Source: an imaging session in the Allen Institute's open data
# A few cells listen to the whole neighbourhood in upper motor cortex

When light forces a small cluster of neurons in the upper layers of motor cortex to fire a burst, almost none of the surrounding cells follow. Most become slightly quieter. In this mouse, however, 17 of 361 active cells followed strongly, and did so for many different stimulated spots. These few cells, called listeners here, accounted for 95% of the excitatory responses detected beyond the reach of the light.

With the stimulation off, nearly all of the listeners turned out to be active together, even when they lay at opposite ends of the imaged field. They behave like somatostatin interneurons, the inhibitory cells known to answer bursts in their excitatory neighbours. No marker identified them, so that name remains an inference from one session in one animal.

## The circuit and the experiment

Layer 2/3 of motor cortex consists mostly of excitatory pyramidal cells, interspersed with inhibitory interneurons. A single pyramidal cell usually has little power over another. Its synapses onto somatostatin interneurons are unusual: they often fail at the first spike but strengthen rapidly during a train. A burst can therefore recruit these interneurons and, through them, inhibit other pyramidal cells. Parvalbumin interneurons, in contrast, can respond to a single spike (Jouhanneau and colleagues, Nature Communications, 2018, working in somatosensory cortex).

The mouse was a nine-month-old female, awake and head-fixed. She carried the light-gated channel ChRmine, together with the calcium indicator XCaMP-G, under the control of the glutamate transporter gene Slc17a6, which should confine both to excitatory neurons. A virus supplied another indicator, GCaMP8s, to the cell bodies of neurons regardless of type. Inhibitory cells should thus be visible but not directly excitable by light.

One plane, 140 µm deep in primary motor cortex, was imaged 58 times a second. For 20 minutes a laser visited 50 sites in mixed order, delivering an 82 ms stimulus about every 1.1 s. The detector repeatedly cut out, leaving 655 clean stimuli at 45 sites. Just over three minutes without any stimulus followed. Finally came a brain-computer interface task, in which the activity of one chosen neuron moved a water spout towards the mouth.

Responses are given as percentage changes in fluorescence, averaged over the 0.3 s after the light unless a peak is named. Distances assume a field of about 830 by 420 µm, which makes cell bodies a plausible 13 µm wide. The scale recorded with the session would double every distance.

## The light drives a small cluster of cells

Of 28 active cells lying directly under a stimulation site, 26 responded. They brightened by a median of 250% and did so on 96% of trials, a size that suggests a burst of spikes. The effect fell away quickly: 47% of cells at 8–20 µm responded, 18% at 20–35 µm and under 2% at 35–50 µm, leaving the listeners aside.

A site drove 1.7 of the active cells on average, or two to three cells when fainter ones are counted, probably along with some above and below the plane. The close neighbours were most likely caught by the edge of the beam. Each stimulus is best understood as a burst in a very small cluster of excitatory cells.

## A few cells collect nearly all the excitation

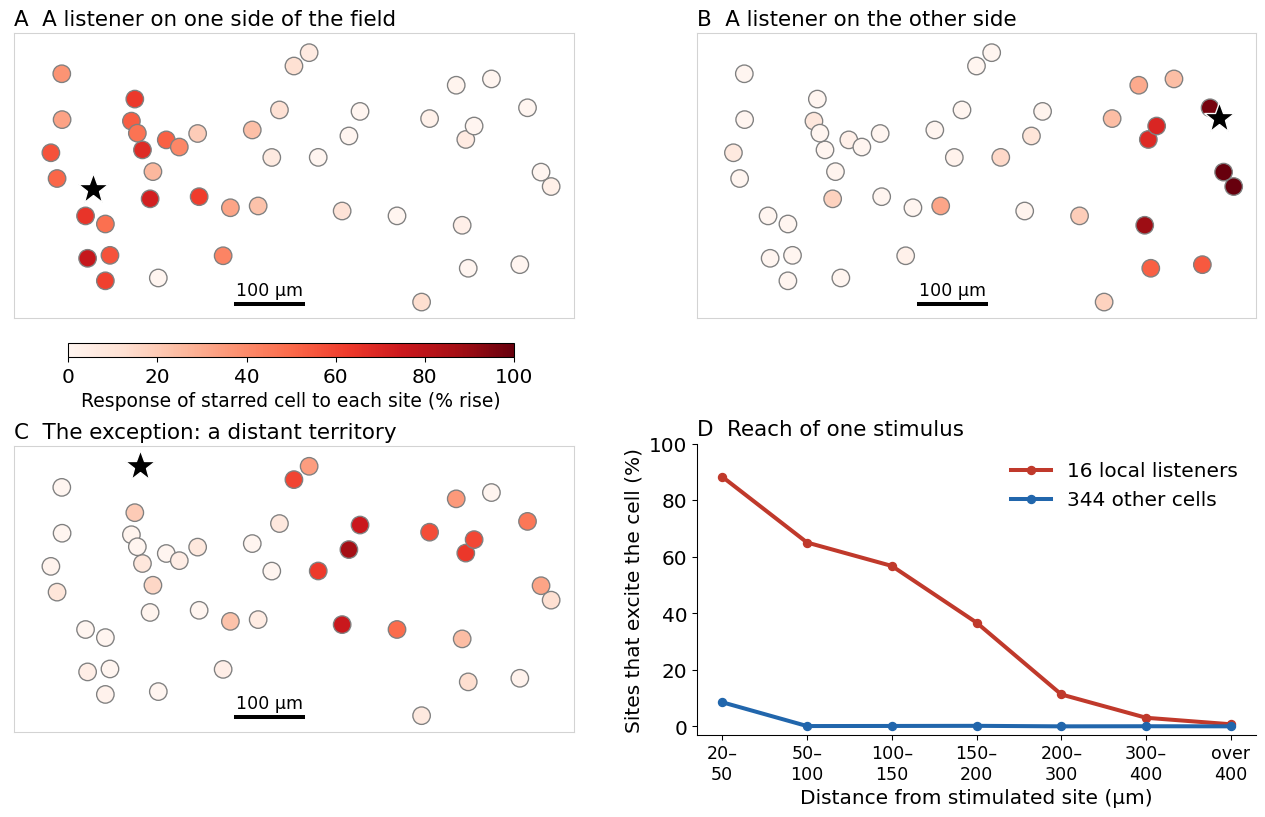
*A–C: each circle is a stimulation site, coloured by the response it evoked in the starred cell. D: how often a site excited a cell, at each distance.*

Beyond 50 µm, excitation was rare. Among 15,819 pairings of a site with a cell, 137 gave a clear response, meaning at least four standard errors above that cell's typical response. Chance would give about six. Of the 137, 130 belonged to the 17 listeners, defined as cells excited by three or more such sites. Individual listeners answered as many as 13. They made up 3–5% of the active cells, depending on how many weakly active cells are included.

Sixteen of them drew on a territory around their own cell body. These local listeners responded to 61% of the sites 50–150 µm away. For all other cells the figure was about 0.1%, or 3 of 2,454 pairings. The listeners still answered 37% of sites at 150–200 µm and 11% at 200–300 µm, but only 1% beyond that. Their territories overlapped enough that 43 of the 45 sites recruited at least one listener, and the typical site recruited three.

The responses were large. An effective site brightened a listener by a median of 59%, and the response was detectable on 73% of single trials. It also lasted through the 20 minutes of stimulation. The first half of the trials alone picked out 14 of the 17 cells and no others. Their responses averaged 75% in that half and 65% in the untouched second half.

The signal came from the listeners themselves. The diffuse tissue around them brightened by just 0.2%, and cells within 30 µm of them dimmed slightly. The probable mechanism is dense convergence: each listener receives synapses from a large share of nearby excitatory cells, and a burst in very few of those is enough to make it fire.

## The listeners seem to be driven through synapses

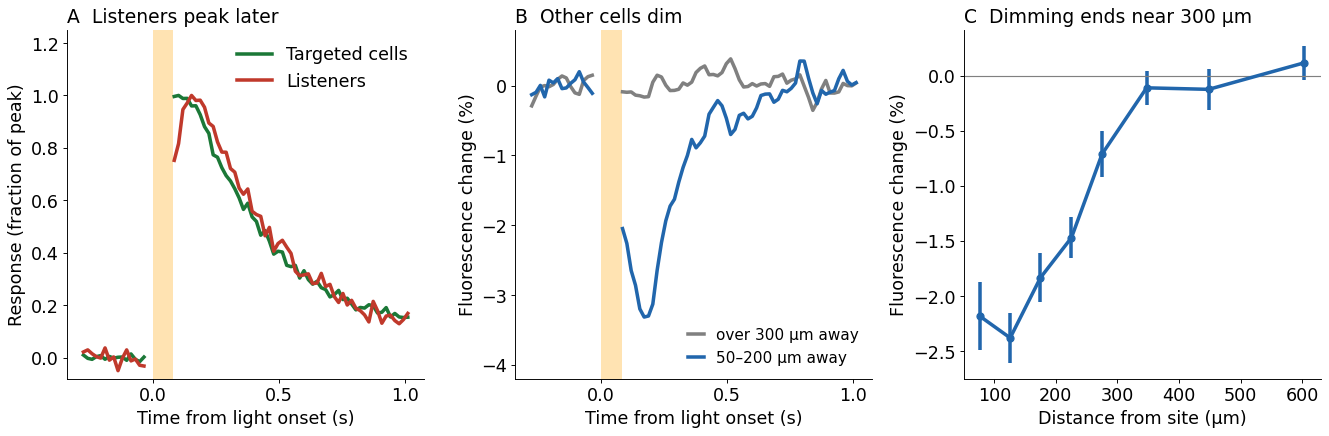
*The orange band marks the light, during which fluorescence cannot be read reliably. A: responses scaled to their peaks. B and C: cells that no distant site excited, with standard errors in C.*

The listeners might simply be cells so sensitive to light that stray photons excite them. Their timing argues against this. Targeted cells were already at their peak when the light ended. Listeners had reached only three quarters of theirs, and kept rising until about 0.16 s after light onset. They had fallen halfway back by about 0.45 s. Cells weakly driven at the edge of the beam peaked as early as the targets, so the lag is not a general property of small responses. Synapses that strengthen during a burst would explain the late rise, although slower calcium handling or a different mix of indicators in the listeners could contribute.

Sites within 50 µm nearly always excited a listener, as either explanation predicts. The sole exception was a listener that ignored sites 16 and 28 µm away, yet brightened by 127% for a site at 64 µm. Across the local listeners, preferences for particular sites that distance could not explain repeated between the two halves of the trials, with a correlation of 0.84. Some sites were simply stronger for every listener, but a correlation of about 0.6 remained after allowing for that. This is what fixed connections of differing strength would produce.

One result does not fit the simplest version of this account. Sites that drove visible cells harder did not recruit listeners any more strongly (rank correlation 0.02). The one site that drove no visible cell at all, even a faint one, still recruited two listeners. Brightness may be a poor guide to a cell's output, or part of the input may come from cells outside the plane, or from dendrites and axons crossing the beam. These responses link a place to a cell, and do not prove a connection between two identified neurons.

## Most other cells are briefly suppressed

The remaining cells moved in the opposite direction. Those 50–200 µm from a site dimmed by 2.2% on average. The effect was small but very consistent, appearing around 43 of the 45 sites and in 261 of 338 cells. It reached a trough of 3.3% at about 0.17 s and was half gone by 0.3 s. It weakened to 1.1% at 200–300 µm and vanished beyond. It thus reached as far as the listeners' excitation and peaked at the same time, although it faded sooner.

The dimming looks like lost spikes. In the 5% of cases in which a cell had been most active beforehand, a nearby stimulus lowered it by about 6% relative to a distant one. In the quieter half of cases the loss was about 2%. Large calcium events occurred about half as often after a nearby stimulus as after a distant one. The diffuse background did not dim. Bright objects with little sign of activity dimmed by 0.7%, so an optical effect could account for up to about a third of the dip.

Net suppression after stimulating single cells is known from visual cortex (Chettih and Harvey, Nature, 2019). Stimulating groups of cells in motor cortex likewise gives excitation nearby and often inhibition farther out (Daie and colleagues, bioRxiv preprint, 2026). In this session, the excited and the suppressed cells were separate populations mingled in the same patch of tissue, and their effects nearly cancelled in the average.

The natural reading is a two-step loop, in which the burst excites the listeners and the listeners inhibit their surroundings. The evidence for the second step is mixed. Sites that recruited listeners more strongly produced deeper suppression (rank correlation −0.39, p = 0.009). Across repeats at a single site, however, the two were unrelated (correlation 0.01). Single trials are noisy, and interneurons that were not seen, including parvalbumin cells, may supply much of the inhibition.

## Left alone, the listeners act as one group

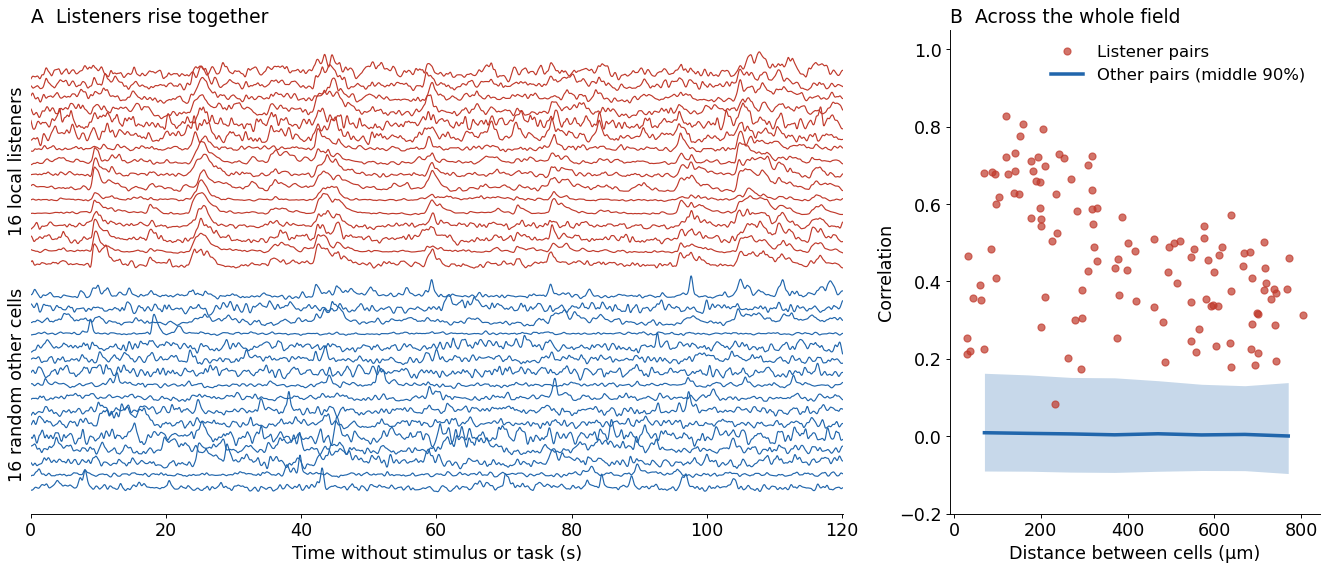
*A: two minutes of spontaneous activity, with each trace scaled separately. B: correlations between pairs of cells during the whole stimulus-free period.*

The listeners were singled out by their responses to light, so their spontaneous activity is an independent test of whether they form a class. Pairs of local listeners had an average correlation of 0.46. Other pairs averaged 0.01. Even listeners more than 400 µm apart, whose territories barely overlapped, were correlated at 0.38.

Their shared activity came in bouts. There were about 15 in 200 s, typically lasting about 2 s. At the peak of a bout the listeners stood about 90% above baseline, against their usual 15%. The average of the other cells barely moved, from 17% to 19%. The listeners were therefore doing more than reflecting the mean activity in the plane.

The bouts tended to coincide with small movements of the brain (correlation 0.34), judged indirectly from bright, nearly inactive objects, so they may accompany fidgeting or arousal. Image motion is unlikely to explain them, since the listeners' correlation remained 0.39 with its estimated contribution removed. Other cells with similar signal quality and similar coupling to the population reached only 0.03. During the task the listeners stayed correlated, at 0.25 against 0.02 for other pairs.

The group probably extends beyond the cells counted here. Of the 20 cells that followed the bouts most closely, 13 were listeners. Four of the remaining seven had each answered one or two distant sites, just short of the definition.

The listeners thus appear to have two sources of drive. A local burst recruits only the nearby members, while something else recruits them across the whole field. That second source could be a long-range or neuromodulatory input. Electrical coupling could help too: in parietal cortex, a subtype of somatostatin cell activates synchronously and is linked by gap junctions (Green and colleagues, Nature, 2023). The resemblance is suggestive, but neither mechanism was tested here.

## One listener attends to somewhere else

The seventeenth listener, shown in panel C of the first figure, broke both rules. It hardly responded to the 11 sites within 200 µm, which raised it by 4% on average. Instead, ten sites 230–580 µm away, all to one side, raised it by 64%. This displaced map repeated between the two halves of the trials (correlation 0.84). The cell also stayed out of the spontaneous bouts, following them with a correlation of 0.11 where the typical local listener reached 0.69.

Its surrounding tissue did not respond, and no other object in the plane shared its activity closely enough to be a duplicate. It might be a different kind of interneuron that samples a neighbouring patch of cortex. It is also faint and lies near the edge of the field, and could be a process belonging to a cell situated elsewhere. Both explanations are guesses.

## In the task, the listeners go quiet between trials

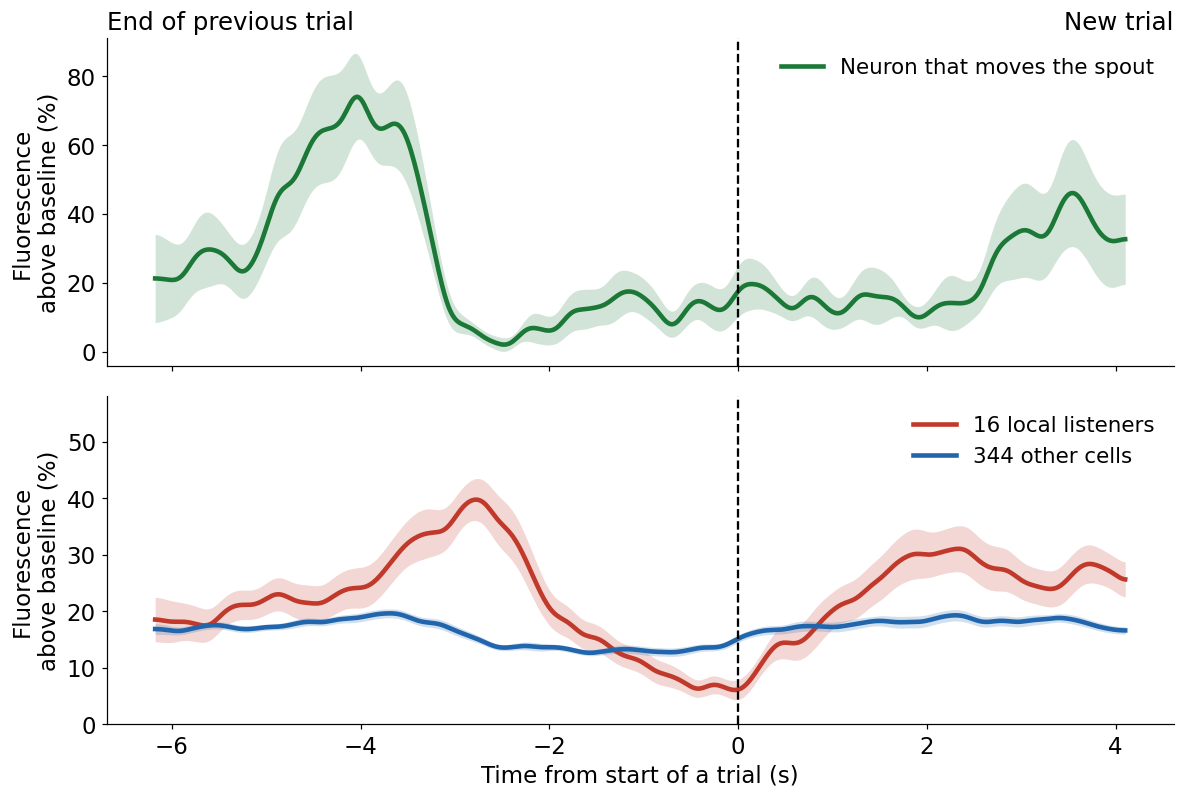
*Averages over 25 trial starts in the last task block, with standard errors.*

The task was troubled. Water drained from under the objective, and the cells' brightness fell by more than half during both long blocks. The mouse succeeded on 56 of 70 trials, but a fading image also weakens the signal that moves the spout, so her performance says little about learning. The logged licks and rewards did not match the imaged trials. The trial starts in the last block did, and they reveal a repeating sequence.

The neuron controlling the spout peaked about 4 s before the next trial began. It produced a large event 3–5 s before the start on 16 of 25 occasions, where about seven would be expected by chance. Much of this is built into the task as Daie and colleagues describe it: the neuron's activity earns the reward, and the next trial starts only after it has quietened and a further 2 s have passed. Under stimulation it had been an ordinary cell. Light aimed at it recruited two listeners and dimmed its surroundings by 2–3%, and no distant site excited it.

The listeners peaked about 1.2 s after this neuron, at 40% above baseline. They then fell to 6% at the start of the next trial, a decline seen on 24 of 25 occasions, and climbed back to 31% over the following 2.3 s. The average of the other cells ranged only between 13% and 20%. The lag behind the controlling neuron is far longer than the lag after a light-evoked burst, so that neuron is unlikely to be driving the peak directly. Licking or movement around the reward is a more plausible cause. Allowing for brain motion reduced the listeners' rise after trial start by about 40%, without abolishing it.

Overall, about a quarter of the active cells changed reliably after the trial began, most of them upwards, including 10 of the 16 local listeners. Brain motion may inflate this count, since a quarter of the bright, nearly inactive objects also changed, and allowing for motion roughly halved the number of cells. Nearly half of the active cells, 173 of 361, showed no sign of responding to trial start and were excited by no stimulation site. Twenty-five trials reveal only strong responses, however, and about one in seven such cells did change as trials ended.

## What this suggests about the circuit

In this patch of motor cortex, a burst in a few excitatory cells did not detectably spread to ordinary cells more than 50 µm away. It was picked up by a small, distinct population, and the surrounding 300 µm became slightly quieter for a few tenths of a second. Calcium imaging misses inputs too weak to cause spikes, so excitatory cells may well be connected without this showing.

If the listeners are inhibitory, any cell that bursts gains a brief advantage over its neighbours. Such competition might help a mouse raise the activity of one neuron without raising the rest, in line with the sparse changes that Daie and colleagues report for this task. The listeners' lull between trials might also release the circuit from inhibition as the next attempt is prepared. Both ideas are speculation. Labelling the listeners, and silencing them during stimulation, would show whether they are the cells that impose the quiet.

